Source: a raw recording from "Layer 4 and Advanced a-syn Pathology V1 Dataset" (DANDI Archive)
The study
Alpha-synuclein preformed fibrils, which seed Lewy-like aggregates, were injected into mouse primary visual cortex (V1). Neuronal calcium was then imaged in vivo to follow layer 4 activity 3-6 months after injection and, in another mouse line, activity at an advanced stage of pathology.

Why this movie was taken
It is one of many recordings, made in different mice, at different months, and in spontaneous or visual stimulation runs. This is a visual stimulation run (DG, read as drifting gratings) 5 months after injection in a live Scnn1a-Cre:GCaMP8s mouse; whether it got fibrils or was a control is not stated. Two-photon imaging shows GCaMP8s, mainly in layer 4 excitatory neurons; it brightens when they fire and does not label aggregates. Left: fluorescence. Right: same field, dF/F against each pixel's 30th percentile in this clip, black 0% to white +63%; fine speckle is noise, embossed edges are tissue motion. Raw frames 682-1281 of 1500 (10 Hz), averaged in fours: 150 frames, 0.4 s apart, 0-59.6 s. Frames were rigidly aligned and smoothed. Stimulus times and scale are not recorded; orientation may be rotated or mirrored. The clip was not chosen for its content.

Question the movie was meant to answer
Which labelled cells, if any, change in calcium signal during the run, when, and how are any changes distributed across the field and over time?

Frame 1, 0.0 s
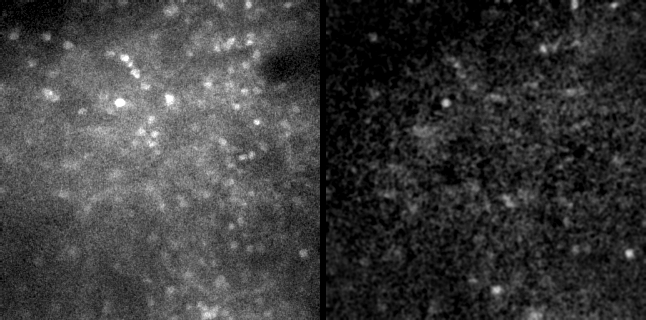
This is layer 4 of visual cortex in a living mouse, where Scnn1a-Cre excitatory neurons receive visual input from the thalamus and pass it to neighbouring layer 4 cells and to layer 2/3. When such a neuron spikes, voltage-gated channels admit calcium, which GCaMP8s binds and brightens; pumps and buffers then clear it. The indicator rises quickly, but decays slowly enough to blend spikes within a burst. Compact spots are mostly cell bodies, and the diffuse haze between them is probably neuropil (dendrites and axons) plus out-of-focus cells. The dark gap beside one cell group is probably a blood vessel's shadow.

The run asks which neurons are recruited, presumably by drifting gratings, in a cortex that may or may not carry seeded alpha-synuclein pathology.

At this moment activity is sparse. The brightest neuron, near a short chain of bright cells, is clearly above its own baseline, as are two dimmer cells far from it. The chain itself and a comparably bright neighbour show only weak elevation, so high raw fluorescence probably reflects indicator level, resting calcium or focus as much as current firing. Neuropil shows no strong, field-wide rise. One frame cannot tell whether the active cells are rising or decaying, or whether a stimulus is on.

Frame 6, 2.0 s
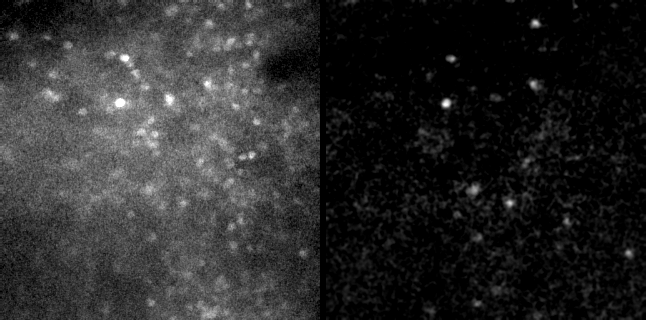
Layer 4 neurons are being recruited one by one rather than as a synchronous population. The brightest neuron was on its way up at the first frame: its GCaMP8s signal climbs over about 0.8 s and then stays high to 2.0 s, so it is probably still firing, since the indicator would otherwise decay. Its signal reaches the +63% display ceiling at 0.8-1.6 s, so the true peak is higher and any slow decline above that level is hidden. One of the two dimmer active cells was instead at the end of its transient and soon fades, while the other persists.

A neuron on the far side of the chain from the vessel shadow flares at 0.4 s, has lost half its signal by 0.8 s and is back down by 1.2 s, consistent with a short burst. The chain's end cell peaks near 1.6 s and is already falling, with its neighbours not following. Several scattered cells rise from about 1.2 s and remain elevated.

Diffuse signal drops unevenly, reflecting less neuropil activity or a slight focus shift. Staggered timing fits differing visual tuning or ongoing activity; without stimulus times, these cannot be separated.

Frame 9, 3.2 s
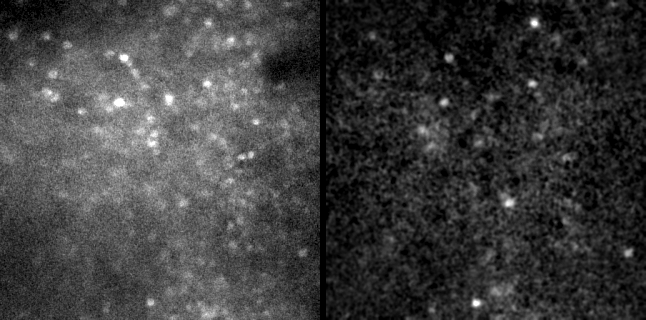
Recruitment is still passing from cell to cell: the brightest neuron is now declining while others take over. Its GCaMP8s signal holds to about 2.4 s, then falls but stays above baseline at 3.2 s, so its firing has probably slowed or stopped and calcium is being cleared. A neuron in the lower field fades gradually over the same period, while a nearby one stays elevated throughout, which probably requires continuing spikes.

The clearest new response is in a cell far from the chain, near the field's lower edge. It jumps from weak to strong within one 0.4 s step and remains high, as expected for a fast indicator during sustained firing. The neuron farthest up the field also stays active.

By 3.2 s, diffuse signal and a loose patch of cells below the brightest neuron look raised. The field-wide part rose at 2.4 s and fell at 2.8 s, so small focus or brightness shifts could explain it; it is not yet evidence of population recruitment.

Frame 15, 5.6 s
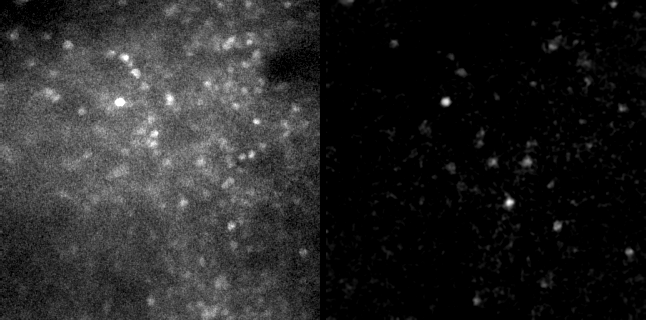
Layer 4 activity is turning over: one set of neurons falls quiet while another is recruited, and some fire again. The neuron farthest up the field fades by about 4.0 s and the one near the lower edge decays over the next second or so, as expected when spiking slows and calcium is cleared.

From 4.0 s a cell in the central cluster rises, followed at 4.4 s by the chain's second cell. Both peak by about 4.8 s, then decline. The brightest neuron, nearly back to baseline at 4.4 s, climbs again to a strong peak at 5.2 s, a second bout of firing. A persistently active neuron below the cluster dips and recovers with it, while two cells between them become clear at 5.2 s. This loose overlap could reflect shared visual drive or ongoing network activity.

At 5.6 s the diffuse signal drops abruptly everywhere, so a focus or brightness shift may exaggerate the apparent declines; the brightest neuron still stands out.

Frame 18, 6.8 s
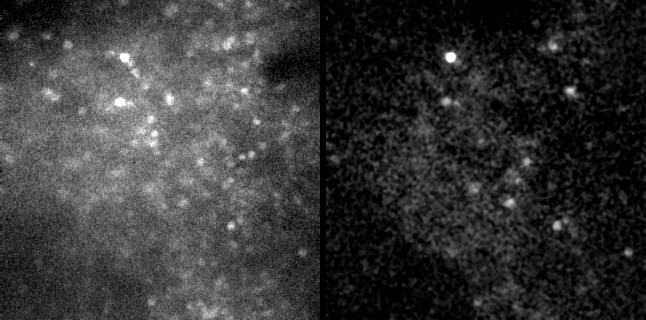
Layer 4 recruits a new set of neurons here while the earlier set winds down. The chain's brightest cell, only weakly elevated through 6.0 s, rises at 6.4 s and becomes the strongest response by 6.8 s. This steep climb over two steps probably reflects a burst of closely spaced spikes, with calcium entering faster than it is cleared. Its nearest chain neighbour does not join, so being adjacent does not make these cells fire together.

A neuron beside the vessel shadow switches on at 6.8 s, while the formerly brightest neuron decays from its second bout. One central-cluster cell fades by 6.4 s, but a few lower neurons stay elevated, probably through continued spiking.

Diffuse signal, lowest at 6.0 s, rises over 0.8 s, most in the middle of the field and toward the side away from the vessel. That could be neuropil activity accompanying a shared input, possibly visual, but earlier swings mean a focus or brightness shift remains possible.

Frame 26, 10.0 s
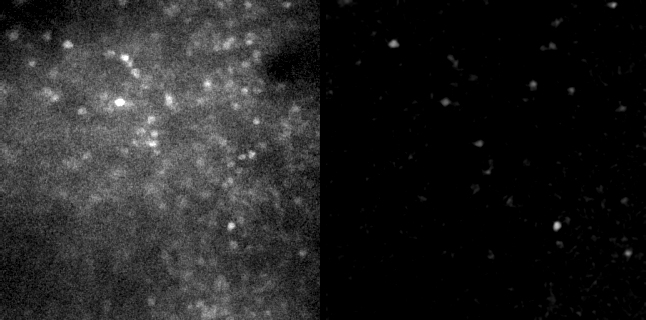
Layer 4 passes activity to another set of neurons, then the field goes quieter. The chain's brightest cell holds a strong GCaMP8s signal through 8.4 s and is largely down by 8.8 s. It sits at the +63% display ceiling throughout, so the flat top may hide variation, but staying that high for 1.6 s probably reflects repeated spiking, and the fall reflects calcium clearance once it slows; blurring at 8.8 s may steepen the drop, but the cell is still low at 9.6 s. The neuron beside the vessel shadow fades over the same period.

A neuron between the chain and the shadow is clearly active by 8.0 s, stays near its peak to 8.4 s, then decays. Two neighbours at the field's edge take turns: one peaks near 8.4 s, the other rises at 8.8 s and is stronger at 9.6 s. A lower-field neuron, nearly silent at 8.0 s, fires again from 8.4 s, peaks at 9.2 s and is still the strongest response at 10.0 s.

Diffuse signal drops sharply by 9.6 s and further by 10.0 s, through less neuropil activity or a focus or brightness change, so dimming shared by many cells need not mean they all stopped firing.

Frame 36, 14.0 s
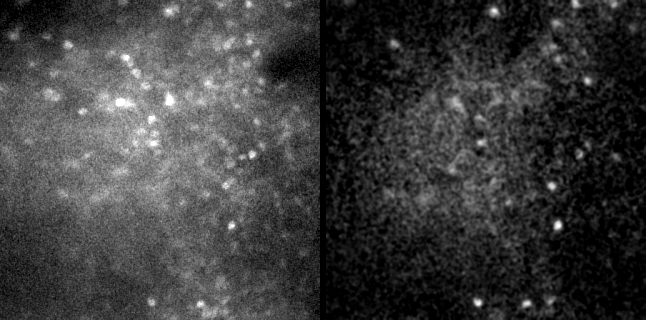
Layer 4 comes out of its lull through staggered recruitment of single neurons, with no synchronous burst across the field. The lower-field neuron fades after 10.0 s, stays weak through 12.8 s, then fires another strong bout from 13.2 s that peaks at 13.6 s, its calcium having largely cleared in between. A neuron at the upper edge, silent at 11.2 s, is bright by 12.0 s, peaks at 12.4-12.8 s and slowly declines. One below the central cluster recovers from 10.4 s, peaks near 11.2 s and fades by 14.0 s. A cluster cell rises from 11.2 s, peaks at 12.4 s and has weakened by 14.0 s, a response of about 2-3 s that probably needs several spikes. A neuron on the vessel side flares at 13.2 s and is largely down by 14.0 s, suggesting a short burst.

The distant cells that stand out together at 14.0 s did not start together. Of two at the lower edge, one was already active by 12.0 s and the other jumps at 13.6 s, its second response; a lower-field neighbour builds over 13.6-14.0 s and a cell below the vessel shadow's edge rises at 14.0 s. Shared visual input with different delays is possible. Diffuse signal also rises, mostly in central neuropil, but changed cell outlines suggest a focus or position shift contributes.

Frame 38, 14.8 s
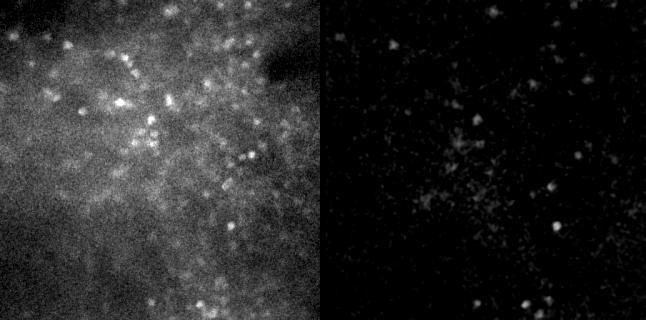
Layer 4 activity thins to a few neurons as the apparent joint activation at 14.0 s breaks up. The lower-field neuron stays strong throughout, probably through continued spiking, while its nearest active neighbour holds to 14.4 s and then weakens. Lower-edge cells separate too: one dims by 14.4 s and another stays elevated, so any input they shared did not give them equally long responses.

New recruitment continues on a small scale. At 14.4 s the central cluster's uppermost cell rises, with a neuron between the cluster and the vessel shadow; both remain visible, though weaker, at 14.8 s. The cluster cell highlighted at 14.0 s is already faint by 14.4 s.

Diffuse signal collapses across the field by 14.8 s, leaving a weak patch below the cluster. Neuropil calcium may be clearing, but so broad a drop in 0.4 s, dimming active cells too, points more to a focus or brightness change.

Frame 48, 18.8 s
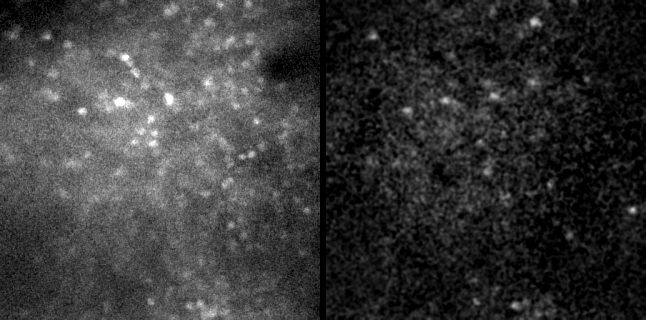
Layer 4 hands activity from the lower-field pair to another small set of neurons. The lower-field neuron winds down after 14.8 s and is nearly silent by 16.8 s, its calcium probably clearing as firing slows. A close neighbour is recruited by 15.6 s but also fades by 16.8 s, a shorter response.

The formerly brightest neuron and a cell on its side away from the vessel are both active at 15.6 s, but only the latter climbs to a strong peak near 16.8 s, then decays slowly through 18.8 s. This probably reflects a burst followed by calcium clearance. A neuron below the central cluster stays elevated from 15.6 to 18.0 s, probably through continued spiking.

Diffuse signal rises at 18.0 s, first on the side away from the vessel, and covers the field by 18.8 s. Neuropil activity may contribute, but the alignment also shifts. Several spots still exceed that haze, notably one at the field's edge on the vessel side and one near the upper edge, suggesting new recruitment.

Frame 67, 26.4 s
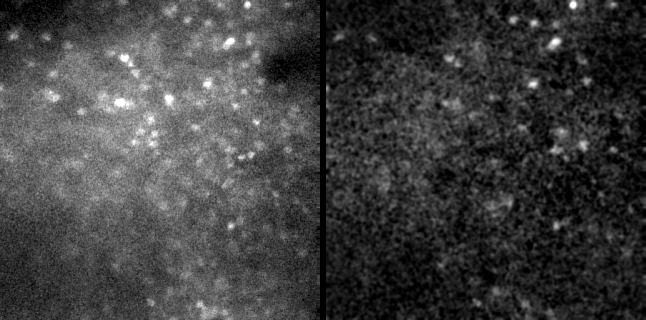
Layer 4 recruits a stronger set of neurons, several of which fire in repeated bouts. The neuron between the chain and the vessel shadow is strong at 20.0 and 21.2 s, about half as strong at 22.4 s and strong again at 24.0 s. One nearer the upper edge fires a strong, short bout at 20.4-21.2 s. A lower-field neuron peaks twice, at 21.2-21.6 and 25.2 s, with its calcium largely cleared by 23.6 s.

The formerly brightest neuron is strongly active by 21.2 s and the chain's brightest cell by 22.0 s. Both climb while the diffuse signal is about half its 20.0 s level, so a field-wide brightness change cannot explain them; local bursts of spikes are more likely. The formerly brightest neuron peaks at 22.0 s and declines first, while the chain cell stays strong to 24.4 s; the order then reverses, as the chain cell decays by 25.2 s and the other fires again before fading. A pair near the upper edge stays elevated for most of the interval, probably through continued spiking.

Later activity favours the vessel side: the neuron beside the shadow builds from 22.4 s to a peak near 25.2 s, and an upper-edge cell is strong at 26.4 s. It is not exclusive, since a neuron at the opposite far edge flares at 25.6 s. Repeated bouts could follow successive gratings or ongoing network activity.

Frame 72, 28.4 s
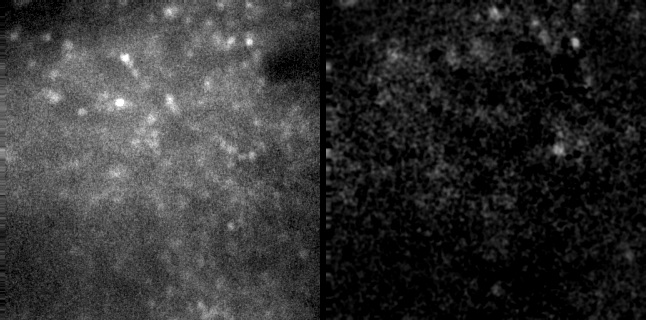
Layer 4 activity contracts to very few neurons, in a stretch where the image itself also blurs. The upper-edge cell and a neuron between it and the vessel shadow stay strong to 26.8 s, then weaken. The neuron between the chain and the shadow falls sooner, its calcium probably clearing as firing slows.

At 27.2 s the chain's brightest cell rises clearly, while the formerly brightest neuron gains only slightly and is near baseline by 27.6 s; the chain cell fades over the next 0.8 s. This is weak evidence for input shared by the two. A neuron right next to the shadow appears at 27.2 s, peaks around 27.6-28.0 s and is the clearest survivor at 28.4 s; several upper-edge neighbours join it at 27.6 s, suggesting local recruitment.

From 27.6 s the diffuse signal drops mainly in the lower field and on the vessel side. Cell bodies lose about a fifth of their contrast against the haze by 28.4 s, the strongest blurring so far, including cells that never fire. A position or focus disturbance therefore exaggerates this quieting and could produce the new spot below the shadow.

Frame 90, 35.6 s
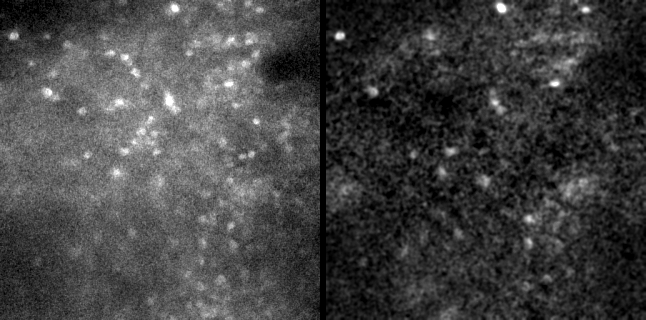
Layer 4 shows a different set of active neurons by the end of this interval, but the plane being imaged changes too. The formerly brightest neuron fires again at 29.2-30.0 s and is weak by 30.8 s, a short burst; one in the lower field on the vessel side starts at 29.6 s and decays over about 2 s. The spot below the shadow is strong from 28.8 to 30.0 s as outlines sharpen, so it is probably an active neuron.

Two lower-edge neighbours build from 30.8 s, are strong together at 32.0 s and decay by 33.6 s, suggesting shared input. An elongated central pair is clear by 32.8 s, a far-edge neuron becomes strong at 34.0 s and two cells below the cluster grow from about 34.0 s; all are active at 35.6 s, probably through continued spiking. The neuron between the pair and the shadow peaks at 32.8 s, dips, then rises again at 35.2 s just as an upper-edge cell jumps to a strong response.

Diffuse signal is low near 31 s, rises briefly at 32.4 s, almost vanishes at 33.6 s, when every response dims, and recovers. Between about 29 and 35 s the pattern of cells that never fire shifts as well, with no sideways displacement left after alignment. A focus change is the likeliest cause, so some new cells may have come into view rather than started firing; abrupt local rises, like those at 35.2 s, are the safer evidence.

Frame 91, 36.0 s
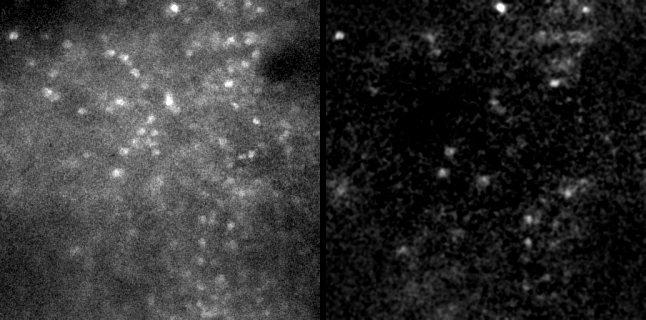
Layer 4 activity narrows to fewer neurons, with cells that were active together separating within 0.4 s. The elongated central pair loses about a third of its GCaMP8s signal above the surrounding haze, and one neuron at the edge away from the vessel falls by more than half, while another on that side, nearer the upper edge, stays strong. The upper-edge cell also holds, and so does the neuron between the pair and the vessel shadow. Both cells below the cluster hold their signal above the haze; the upper one looks dimmer only because the tissue around it dims. Such uneven outcomes suggest that some cells keep spiking while others slow and clear calcium.

Diffuse signal falls steeply, most in the central neuropil and the tissue just above it. Less neuropil activity may contribute, but several cell outlines also change, so a small focus or position shift probably exaggerates the fading. The cells that hold against this drop are the firmer evidence for continued firing. A compact spot now stands out of the lower vessel-side haze; one frame cannot show whether it is newly recruited or merely unmasked.

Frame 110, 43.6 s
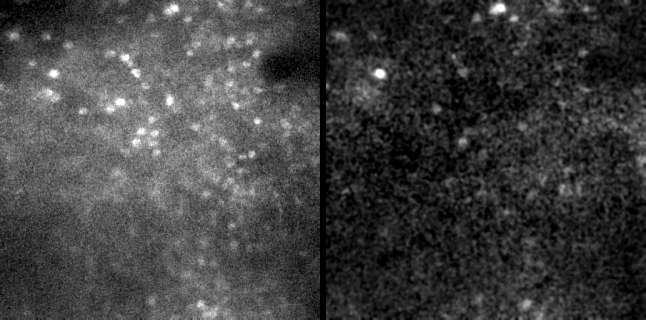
Layer 4 activity moves from the two neurons below the central cluster to other small groups. Both of that pair strengthen after 36.0 s, the lower peaking near 37.6 s and the upper staying strong from 37.6 to 38.8 s; both are weak by 40.0 s, probably an overlapping bout of spiking followed by calcium clearance. Activity then touches the chain in turn, its end cell at 38.4 s, its brightest cell by 40.0 s and the next at 40.4 s, all modestly. Cluster cells also take over separately, one at 39.2-40.0 s and another by 41.2 s.

The strongest new response is a neuron on the side away from the vessel, which builds from 39.2 s and is strong by 40.8 s. It then stays near 40% above its surroundings and reaches 47% at 43.6 s; it looks dimmer at 42.4 s only because the diffuse signal dips, so this is one continuous bout, which probably requires ongoing spikes. Nearby haze may be local neuropil or out-of-focus cells. The upper-edge cell is more persistent still, close to the display ceiling through the whole interval, with its neighbour joining at 39.2-39.6 s.

The lower vessel-side spot fades, returns and disappears alongside distant cells, so focus or position may contribute. The broad rise at 43.6 s, with altered outlines, is similarly uncertain.

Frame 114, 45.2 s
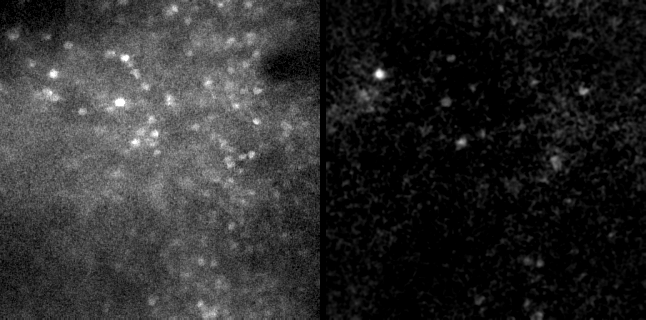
Layer 4 narrows again, with one neuron sustaining its response while others fire briefly around it. The neuron on the side away from the vessel stays strong throughout, even as the diffuse signal collapses, so continued spiking is likely. The upper-edge cell, strong without a break since 35.2 s, holds to 44.0 s and then fades stepwise, weak by 45.2 s, probably clearing calcium as firing slows. Its bout lasted almost 9 s.

The central cluster's lower cell jumps at 44.0 s, holds to 44.4 s and then weakens, a shorter bout its cluster neighbours barely share. In the lower field, one of two adjacent cells rises at 44.0 s and the other joins at 44.4 s; both then fade, so any common input did not start them together. A vessel-side neuron appears at 44.4 s and is still visible at 45.2 s.

By 45.2 s the formerly brightest neuron and a cell below the shadow rise modestly against the falling background, suggesting new firing. The abrupt diffuse drop probably includes a focus or brightness shift, exaggerating the other declines.

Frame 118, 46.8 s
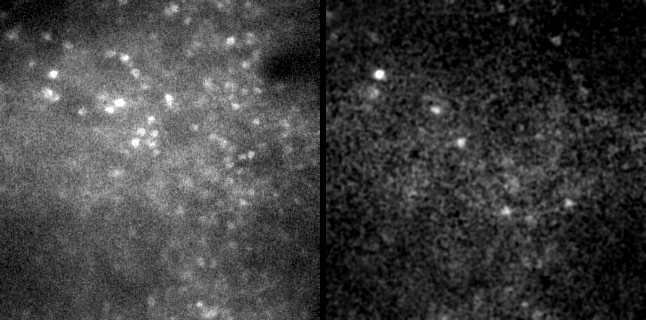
Layer 4 passes through a near-silent moment, then recruits a few scattered neurons while one keeps firing. The strong neuron on the side away from the vessel barely changes even when the diffuse signal reaches its low at 45.6 s, supporting continued spiking. The formerly brightest neuron's modest response lasts to 46.0 s and then fades. Its immediate neighbour appears at 46.0 s, while the background is still low, and holds to 46.8 s, so this is probably real recruitment with only partly overlapping timing. The cell below the shadow stays active to 46.0 s, then declines.

The central cluster's lower cell nearly loses its signal by 46.0 s, returns at 46.4 s and is strong at 46.8 s, probably a second bout of firing. Two lower-field neurons also stand out by 46.8 s.

Diffuse signal recovers from 46.0 s, first in the centre and vessel side. Neuropil activity may contribute, but the cluster sharpens as the chain's brightest cell dims, so a focus shift probably contributes too.

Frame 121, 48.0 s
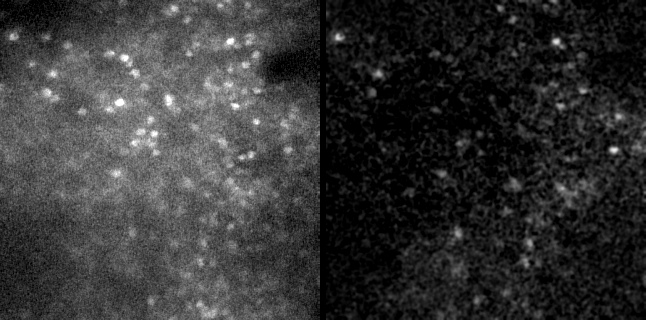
Layer 4 activity leaves the side away from the vessel and builds on the vessel side. The neuron that had stayed strong since about 40.8 s holds to 47.2 s, then decays stepwise to about half by 48.0 s, so its long bout of spiking has probably slowed or ended. Its neighbour, just visible at 46.8 s, peaks at 47.2 s and fades, a shorter response. The cluster's lower cell and the formerly brightest neuron's neighbour decline from 46.8 s, consistent with calcium clearance.

A neuron below the vessel shadow climbs in two steps, from weak at 46.8 s to strong at 47.6 s, and stays high, with a weaker cell above it joining by 47.6 s. A lower-field cell also becomes clear at 47.6 s and persists, while a cell near the upper edge strengthens gradually. A far-edge neuron on the opposite side rises at 48.0 s, so the shift is not exclusive.

Diffuse signal falls mainly in the centre and away from the vessel, while a lower vessel-side patch peaks near 47.6 s. This may be local neuropil activity, though a tilt or focus shift could also produce it.

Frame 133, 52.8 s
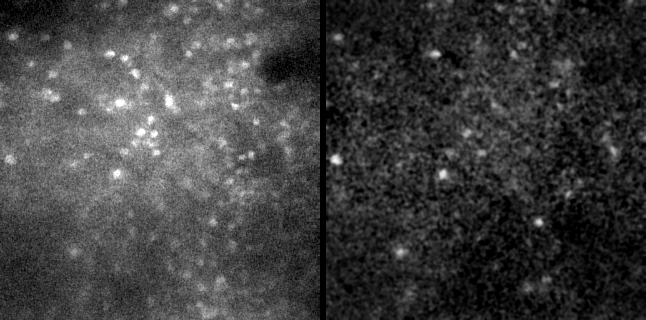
Layer 4 activity leaves the vessel side and is taken up by a few widely separated neurons. The neuron near the upper edge on the vessel side is weak by 48.8 s and silent by 49.6 s, and a lower-field cell active there roughly halves by 49.6 s. The one below the vessel shadow weakens but persists to 52.0 s, so its spiking has probably slowed rather than stopped. The upper-edge cell that had fired so long earlier jumps again at 49.2 s within one step, then decays slowly over several seconds.

The clearest sustained response comes from the neuron below the central cluster: it remains visible when the diffuse signal collapses at 49.6 s, is strong from 50.4 to 52.4 s, then eases, probably reflecting a prolonged bout of spikes. A lower-field neuron joins by 51.2 s and stays active. The chain's end cell farthest from the cluster lights up at 52.0 s without its neighbours, again showing that adjacency does not impose joint firing. By 52.8 s a far-edge neuron away from the vessel and another lower-field cell appear.

The 49.6 s collapse and uneven recovery probably include a focus or brightness shift, but these staggered local rises do not follow it.

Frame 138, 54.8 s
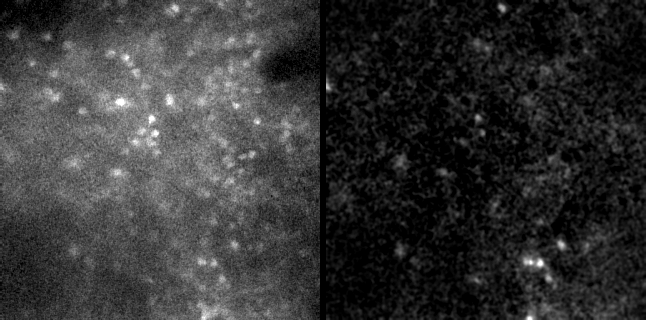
Layer 4 activity gathers in a small group of neurons in the lower vessel-side field, recruited in sequence while earlier responders fall quiet. The chain's end cell, the far-edge neuron and then the neuron below the central cluster decline, their calcium probably clearing as firing slows. The lower-field cell already active at 52.8 s is nearly down by 54.4 s. Below it, one neuron rises at 53.2 s and another at 53.6 s; both peak near 54.0 s and then ease. A close pair appears together at 54.4 s and is the strongest response by 54.8 s, as a lower-edge cell also brightens.

The pair climbs while the central diffuse signal falls, so local bursts of spikes are more likely than a field-wide brightness change. Shared input or local excitation could explain the clustering, but the order does not show activity passing directly between these cells. Elsewhere, the cluster's uppermost cell and an upper-edge neuron peak near 54.0 s and persist more weakly, so recruitment is not purely local.

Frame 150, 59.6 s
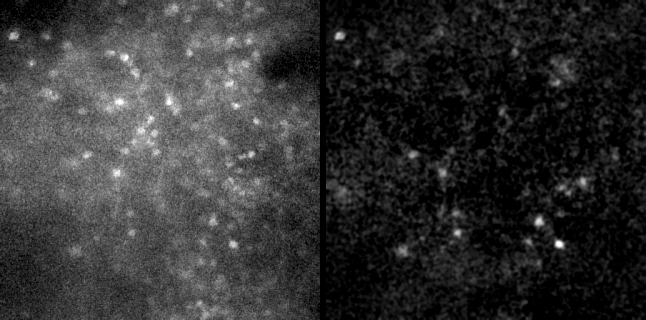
Layer 4 hands activity from the close lower-field pair to their neighbour on the vessel side, then spreads it again among scattered neurons. The pair fades from 54.8 s and is nearly silent by 58.0 s, its calcium probably clearing. The neighbour, already active, strengthens by 56.4 s and stays high to 59.6 s. It stands out even when diffuse signal is very low at 57.2 and 58.0 s, so continued spiking is likely.

A neuron near the far edge away from the vessel flares at 56.4 s and is gone by 58.0 s, a shorter burst. A lower-field neuron on that side peaks at 56.4-57.2 s, then weakens. Of two cells below the cluster, the upper leads at 57.2 s and the lower is stronger by 59.6 s. Another neuron, just above the sustained one, builds from 58.0 s.

Neurons beside the vessel shadow brighten at 58.8 s with local haze. At 59.6 s a far upper-edge cell joins, but altered cluster outlines make the weaker late spots less certain. The clip ends as it began: sparse, staggered firing, with stimulus drive unresolved.

